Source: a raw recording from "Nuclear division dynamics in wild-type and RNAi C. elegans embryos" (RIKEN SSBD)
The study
A collection of 3D time-lapse DIC recordings of early C. elegans embryos, either wild type (N2) or with one gene silenced by RNAi, made to measure nuclear division dynamics.

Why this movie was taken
It is one recording of the collection, of one embryo after RNAi of mdt-30 (F44B9.7). It was not chosen for what it shows and may be uneventful. The collection also holds wild-type recordings for comparison. Imaging is label-free DIC, so there is no fluorescent marker and grey levels are optical contrast, not the amount of any molecule. The six panels are six focal planes of the same embryo, 3.5 µm apart, in reading order; a nucleus can pass from one panel to the next, or lie between planes. Scale 0.158 µm per pixel. There are 179 frames, 40 s apart, from 0 to 118.7 min; time zero is the start of recording, and time since fertilisation is not recorded. Anterior is not marked. Each frame was shrunk and divided by its median brightness, so overall brightness changes between frames cannot be interpreted. 31 frames are missing from this copy and are black; this is not an event in the embryo.

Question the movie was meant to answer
When and where do the nuclei divide and move in an embryo with mdt-30 silenced, and does this differ from wild type?

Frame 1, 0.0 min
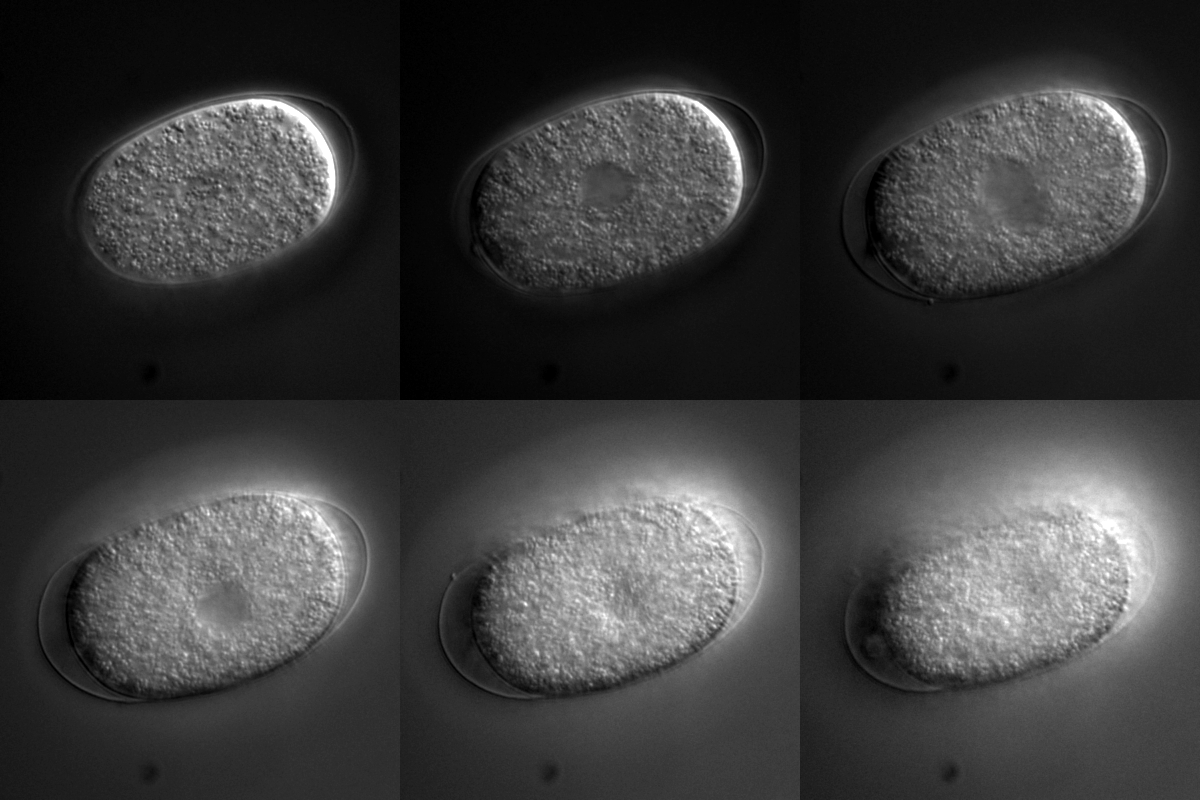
The embryo is a one-cell *C. elegans* zygote with its two pronuclei apparently met near the cell centre, shortly before first mitosis. Yolk granules and other organelles make the cytoplasm grainy in DIC, while the pronuclei exclude them and appear as smooth areas. These areas shift sideways through the second to fourth planes, and in the third they form one elongated patch, as expected of two pronuclei pressed together and stacked obliquely. No furrow divides the cell. The eggshell encloses it with fluid-filled space at both ends; a small round body in one end space may be a polar body, which would hint at anterior, but this is tentative.

In wild type, sperm-derived centrosomes organise the microtubules that bring the pronuclei together, centre them and rotate the pair onto the long axis. PAR polarity then pulls the spindle posteriorly, giving a larger AB and smaller P1, which divide asynchronously.

*mdt-30* encodes a predicted subunit of Mediator, which links transcription factors to RNA polymerase II. Because the earliest divisions rely largely on maternal products, RNAi defects might appear only later, once zygotic transcription matters, unless depletion already impaired the mother's germline. Nothing here is clearly abnormal, and one frame cannot reveal timing.

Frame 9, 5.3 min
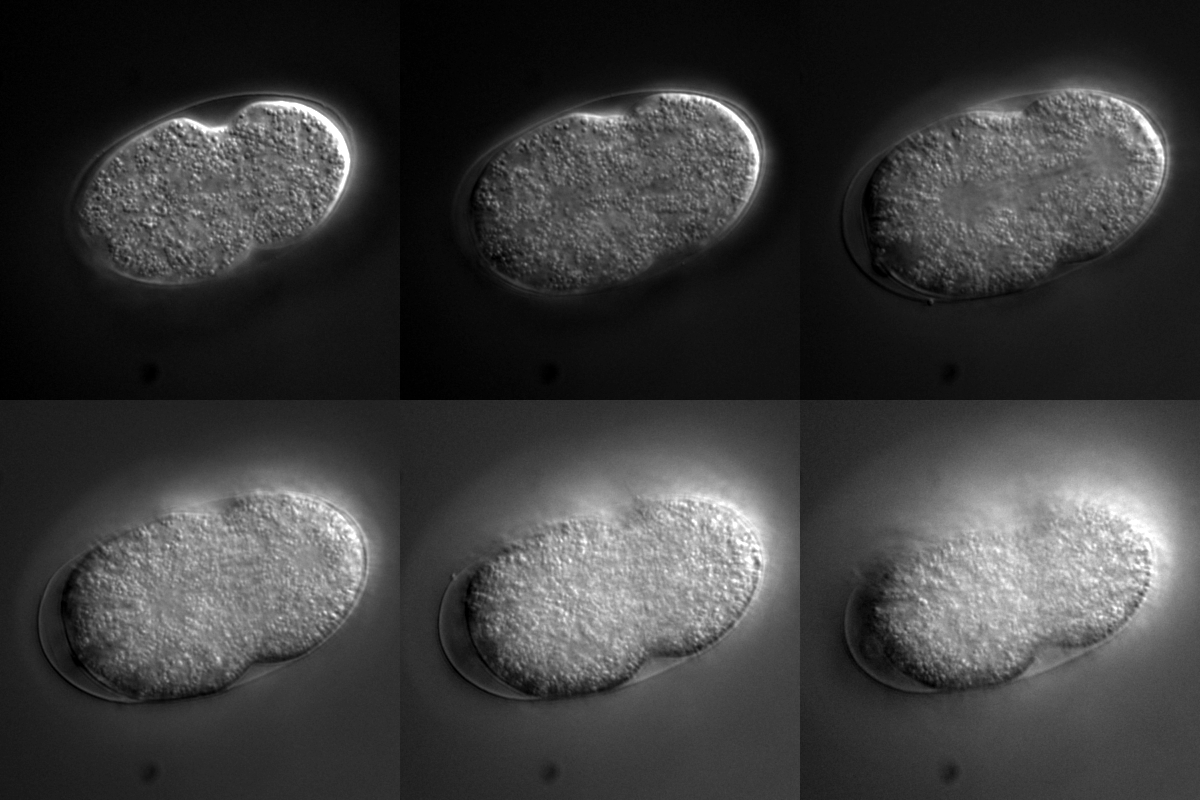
The zygote has gone through its first mitosis and is now pinching in two. The smooth pronuclear area, still plain at 0.7 min, has shrunk and blurred by 2.0 min, consistent with nuclear envelope breakdown. A small granule-poor spindle area persists through 3.3 min. By 4.7 min it has lengthened along the long axis, indicating anaphase, as a shallow furrow appears. The furrow deepens markedly within the next 40 s but has not closed.

Anaphase spindle signals, probably acting through RhoA, drive actomyosin constriction at the furrow. Granule-poor asters flank the spindle, one closer to its cell end, and the furrow marks off a smaller portion there. This suggests the end opposite the possible polar body is posterior, with the future P1, and that cortical pulling displaced the spindle. The elongating cell also fills much of the eggshell space at that end.

Breakdown to furrowing within about 4 min is close to wild-type timing, so *mdt-30* RNAi shows no obvious defect yet.

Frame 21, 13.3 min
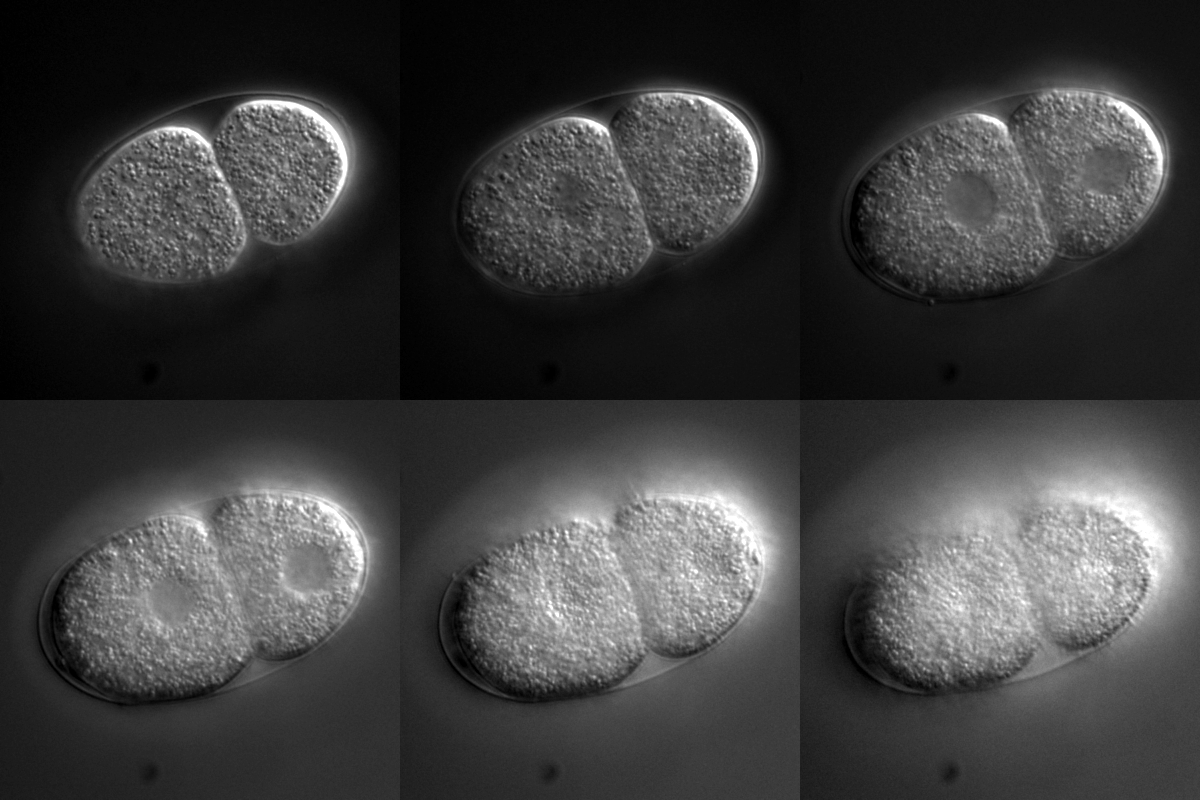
The first cleavage is complete, and both daughters are now in interphase with rebuilt nuclei. A boundary spans the embryo by 6.7 min, separating the larger presumptive AB from the smaller P1, which strengthens the earlier posterior assignment. A smooth nuclear area is clear in P1 by 8.0 min, and AB's is distinct near the new boundary by 9.3 min. By 13.3 min both are round and enlarged, with AB's the larger. This growth probably reflects nuclear import and chromatin decondensation, with DNA replication likely under way.

AB's nucleus has moved from the boundary toward its cell's centre, probably carried by centrosomes and microtubules connected to the cortex. P1's nucleus sits somewhat toward the posterior. AB has also expanded into most of the anterior eggshell space as the embryo's shape relaxes after cytokinesis.

Both nuclei remain intact, so neither cell has visibly entered mitosis. Unequal division and nuclear reformation look wild-type-like; any effect on AB–P1 asynchrony cannot yet be judged.

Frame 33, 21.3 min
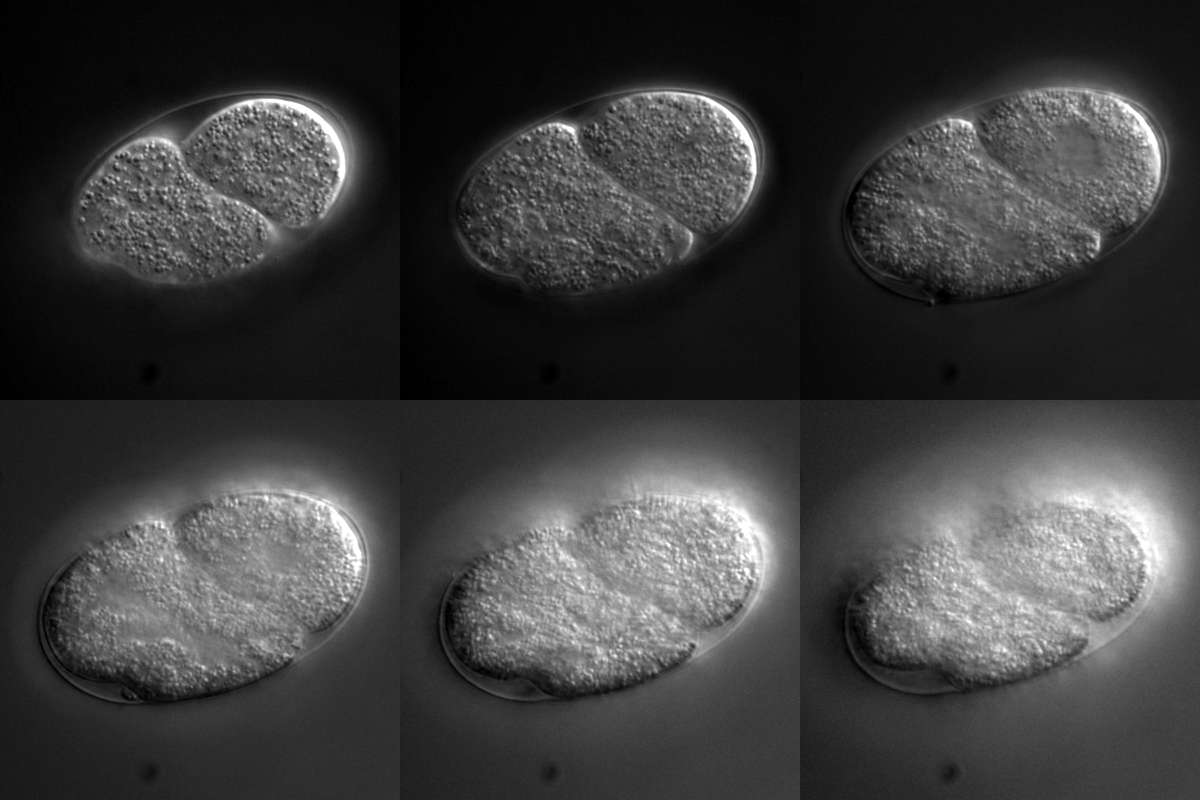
AB has entered mitosis ahead of P1 and is now in anaphase, which establishes asynchrony between the sister cells. AB's nucleus is still distinct at 17.3 min, is shrunken and angular at 18.7 min, and is only a small granule-poor remnant by 20.0 min, consistent with envelope breakdown and spindle assembly. P1's nucleus stays intact through 20.0 min, having enlarged and drifted toward its cell's centre. By 21.3 min its outline has softened, so breakdown may be approaching.

The fastest change comes in the last 80 s: AB stretches obliquely and slides along P1, tilting their shared boundary. Two separated granule-poor areas in AB suggest an elongating spindle skewed by the confining eggshell. A dent in AB's free surface may be early furrowing. In wild type, this skew puts ABp posterior and dorsal; here, P1 is displaced toward the presumptive ventral side.

AB-first order is wild-type-like, probably reflecting PAR-dependent differences in cell-cycle regulators. *mdt-30* RNAi shows no obvious defect yet.

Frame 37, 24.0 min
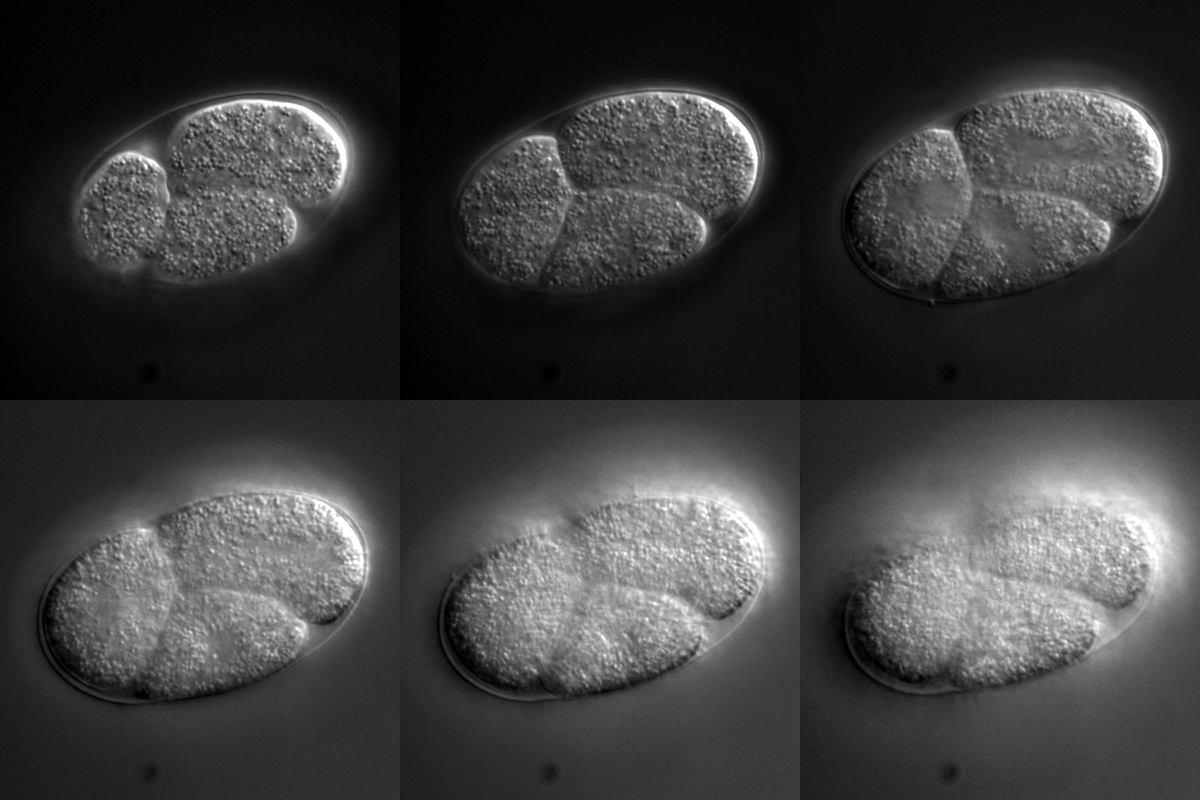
AB has finished cytokinesis, making a three-cell embryo, while P1 has advanced through mitosis toward its own division. At 22.0 min a boundary already crosses AB in the fourth to sixth planes, whereas the first planes show only a notch; by 24.0 min it spans the whole stack. The actomyosin furrow therefore closed unevenly, ahead on the deeper side. Smooth patches in both daughters may be asters or reforming nuclei, but no round nucleus is clear yet.

The presumptive ABp now lies alongside P1, which has lengthened beside it, supporting the oblique division noted earlier. P1's broad nuclear area has become a narrow granule-poor band along the embryo's long axis, consistent with a spindle in late metaphase or anaphase. No furrow is visible. In wild type, PAR-dependent centrosome rotation sets this axis, allowing P1 to separate EMS from P2.

P1 trails AB by roughly 2–3 min, near the wild-type delay; missing time points limit precision. *mdt-30* RNAi still shows no clear defect.

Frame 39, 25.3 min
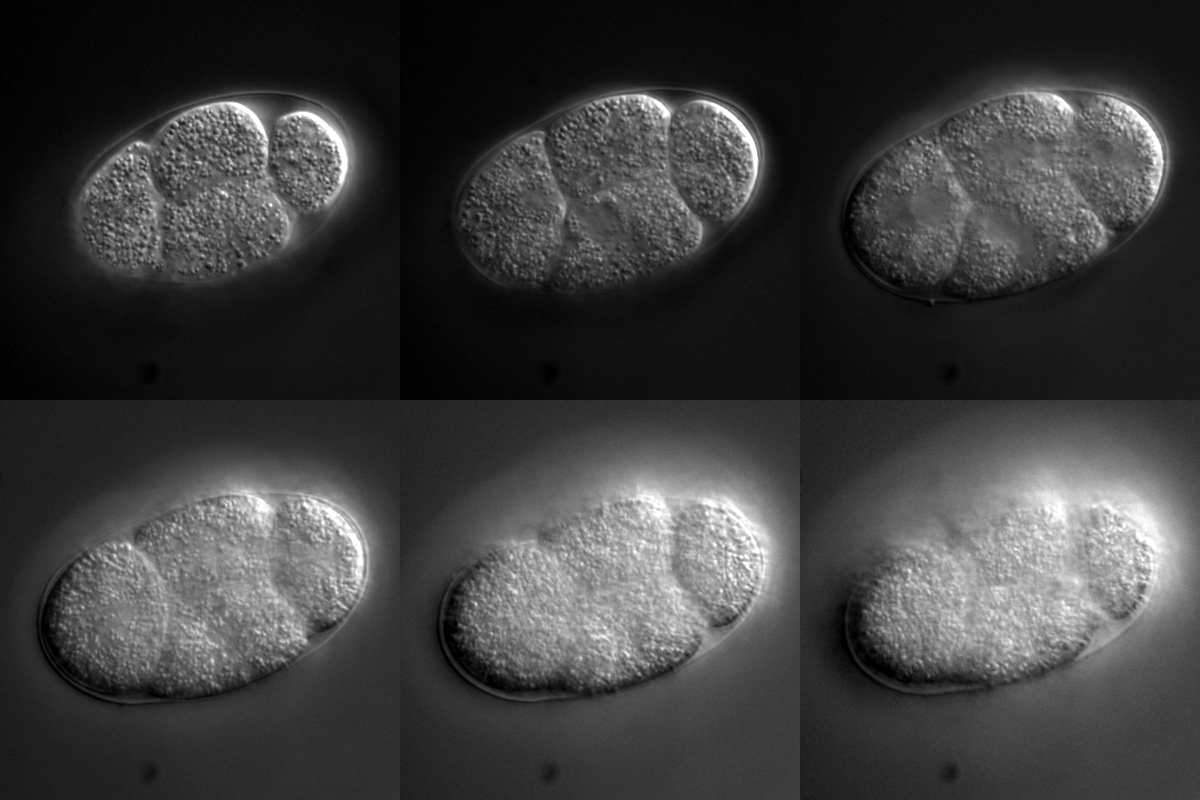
P1 has now divided, giving the four-cell embryo: a larger EMS beside ABp and a smaller P2 at the posterior end. This confirms that its granule-poor band was a spindle. No furrow was visible at 24.0 min, but a cleft now separates the daughters in the first two planes. In the third and fourth planes it is less distinct, with a granule-poor zone near the division site, so the actomyosin ring may still be closing around the spindle midzone there. The size difference probably reflects posterior spindle displacement under PAR control.

As P1 splits, P2 rounds up into the posterior space and ABp's posterior end reaches it, completing the diamond arrangement. In wild type, P2 signals to ABp through APX-1/GLP-1 Notch and to EMS through Wnt; the contacts are in place, but signalling is not visible.

ABa and ABp show clearer smooth areas near their shared boundary, probably reforming nuclei. P1's lag remains about 2–3 min, with no clear *mdt-30* defect.

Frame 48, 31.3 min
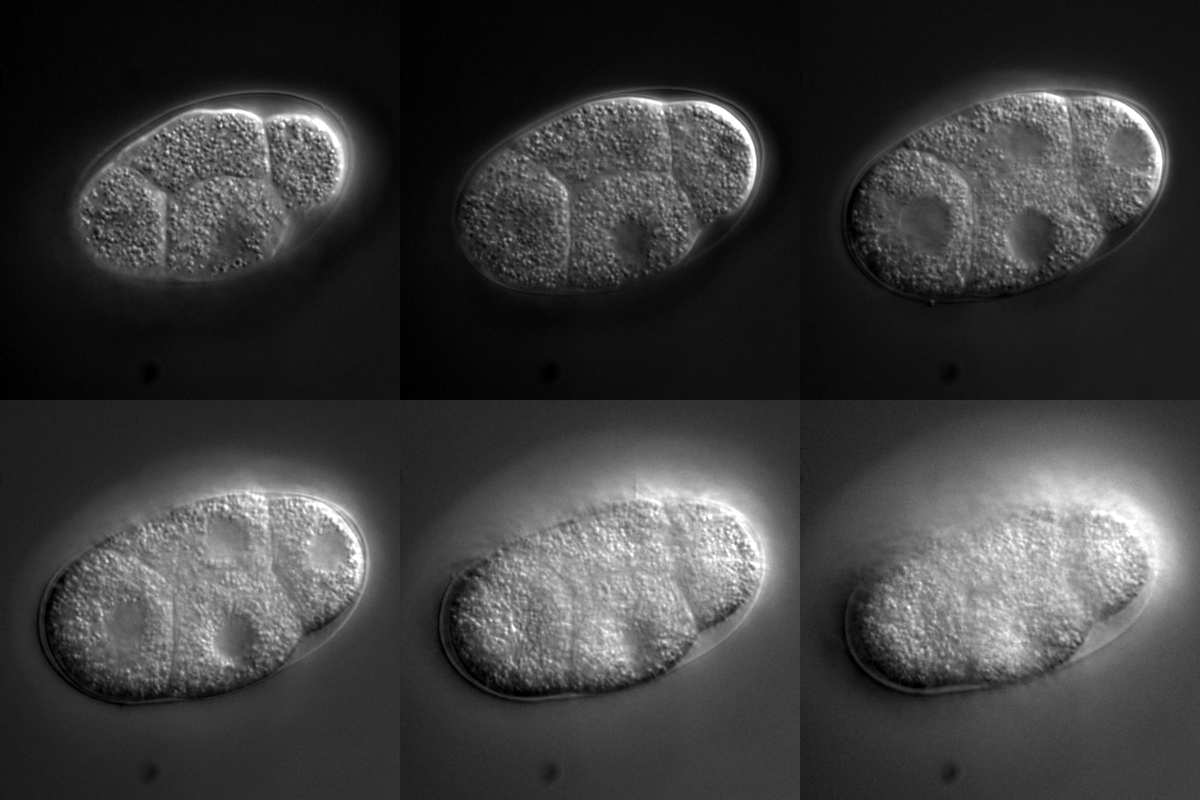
The four cells are in interphase, rebuilding and enlarging their nuclei while they spread into tighter contact. The AB daughters lead: ABa and ABp show recognisable nuclei by 26.7 min, while those of EMS and P2 become apparent around 27.3–28.0 min and are distinct by 30.7 min. This order carries forward the AB–P1 asynchrony. ABp's nucleus moves away from the ABa boundary into its cell's interior, probably carried by centrosomes and microtubules. All four nuclei still look intact at 31.3 min, so no new mitosis is evident.

EMS flattens and extends anteriorly along ABa's presumptive ventral side, while the outer notches between cells become shallower. Relaxation after cytokinesis and cell–cell adhesion within the confining eggshell could explain this; active cortical protrusion may contribute, as EMS also spreads beneath ABa in wild type. P2 keeps broad contact with EMS and touches ABp, preserving possible signalling interfaces.

Nuclear reassembly and cell arrangement show no obvious *mdt-30* defect; the next divisions will test cycle timing.

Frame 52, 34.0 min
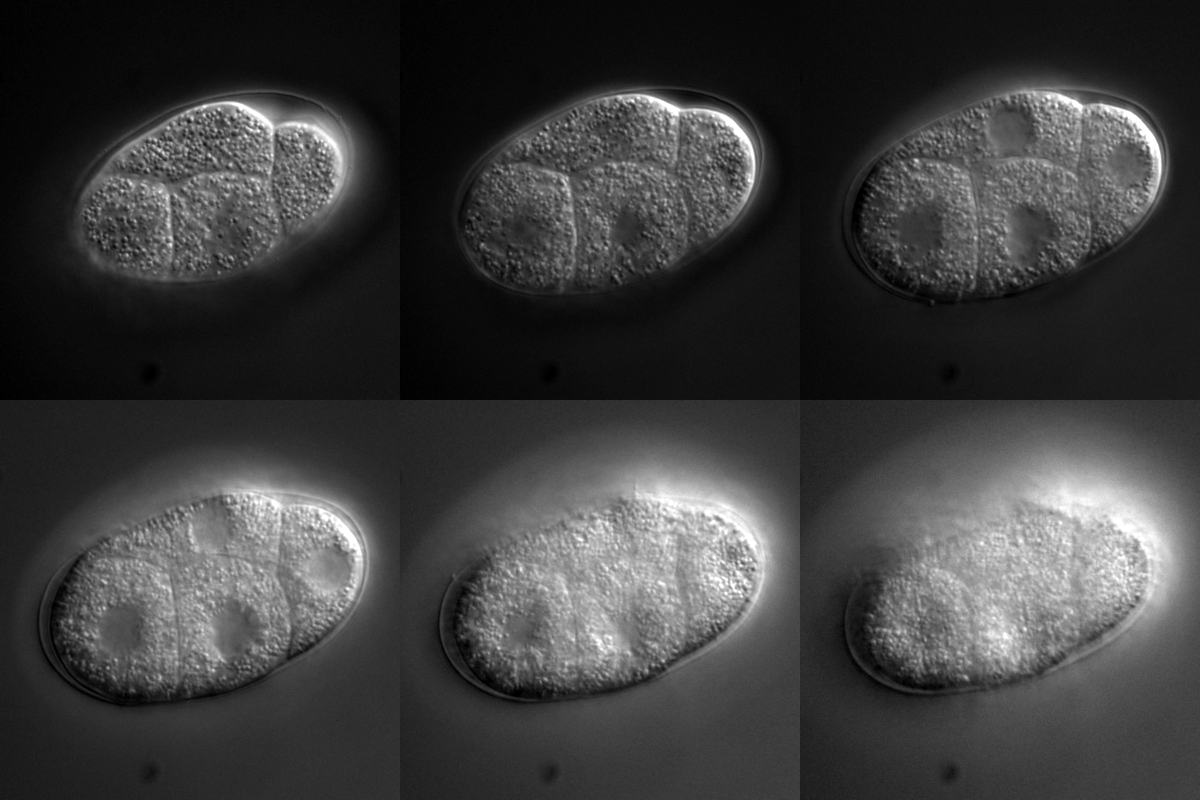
The AB daughters are entering their next mitosis together, ahead of EMS and P2. Their nuclei stay well defined through 33.3 min, but by 34.0 min both look smaller and blurred at the edges, consistent with nuclear envelope breakdown beginning. EMS and P2 nuclei keep crisp outlines, so the AB lineage's faster cycle persists. AB's breakdown at about 19–20 min implies a cycle of roughly 14–15 min, near wild type, with no clear *mdt-30* defect.

ABa and ABp also round up, bowing into EMS, probably as mitotic cortical tension rises. ABp's nucleus shifts from near its posterior–dorsal edge toward the cell centre, probably carried by its centrosomes. ABa's smooth region now reaches the deepest plane; its spindle may be forming along the depth axis, the expected left–right direction, but cell rounding could also explain this.

EMS is pushed outward, with its nucleus near the ventral surface, deepening its notch with P2. P2 spreads along ABp's posterior face, broadening the contact through which Notch signalling could act.

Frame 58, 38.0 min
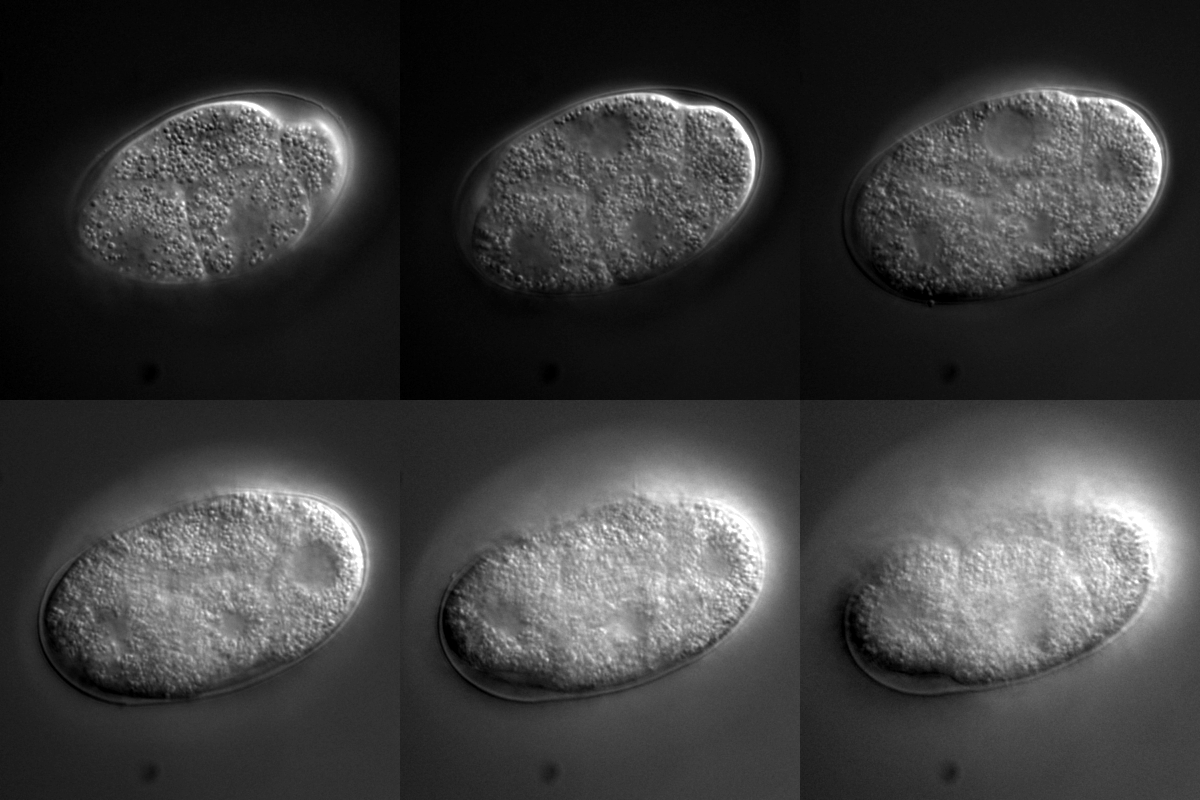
The AB daughters have gone through anaphase and are separating left from right, while EMS and P2 remain in interphase. From 34.0 to 36.7 min ABa and ABp lose distinct nuclei, but they change shape little. By 38.0 min granule-poor areas, probably asters around separated spindle poles, lie in both the shallow and deep planes of each cell. This supports the depth-axis spindles suggested earlier. The cell edges blur in the middle planes, where furrows may be forming, but completed cytokinesis is not evident.

The dividing cells also twist: the ABa–ABp boundary shifts posteriorly in shallow planes and anteriorly in deep ones, and the aster regions follow. In wild type, chiral actomyosin flows drive such a skew, placing left daughters anterior to right ones. The deep side is therefore probably left, though the viewing direction is not recorded.

EMS's intact nucleus has moved shallower, probably displaced by its dividing neighbours, and P2's also remains intact. AB-first timing still looks wild-type-like, with no clear *mdt-30* defect.

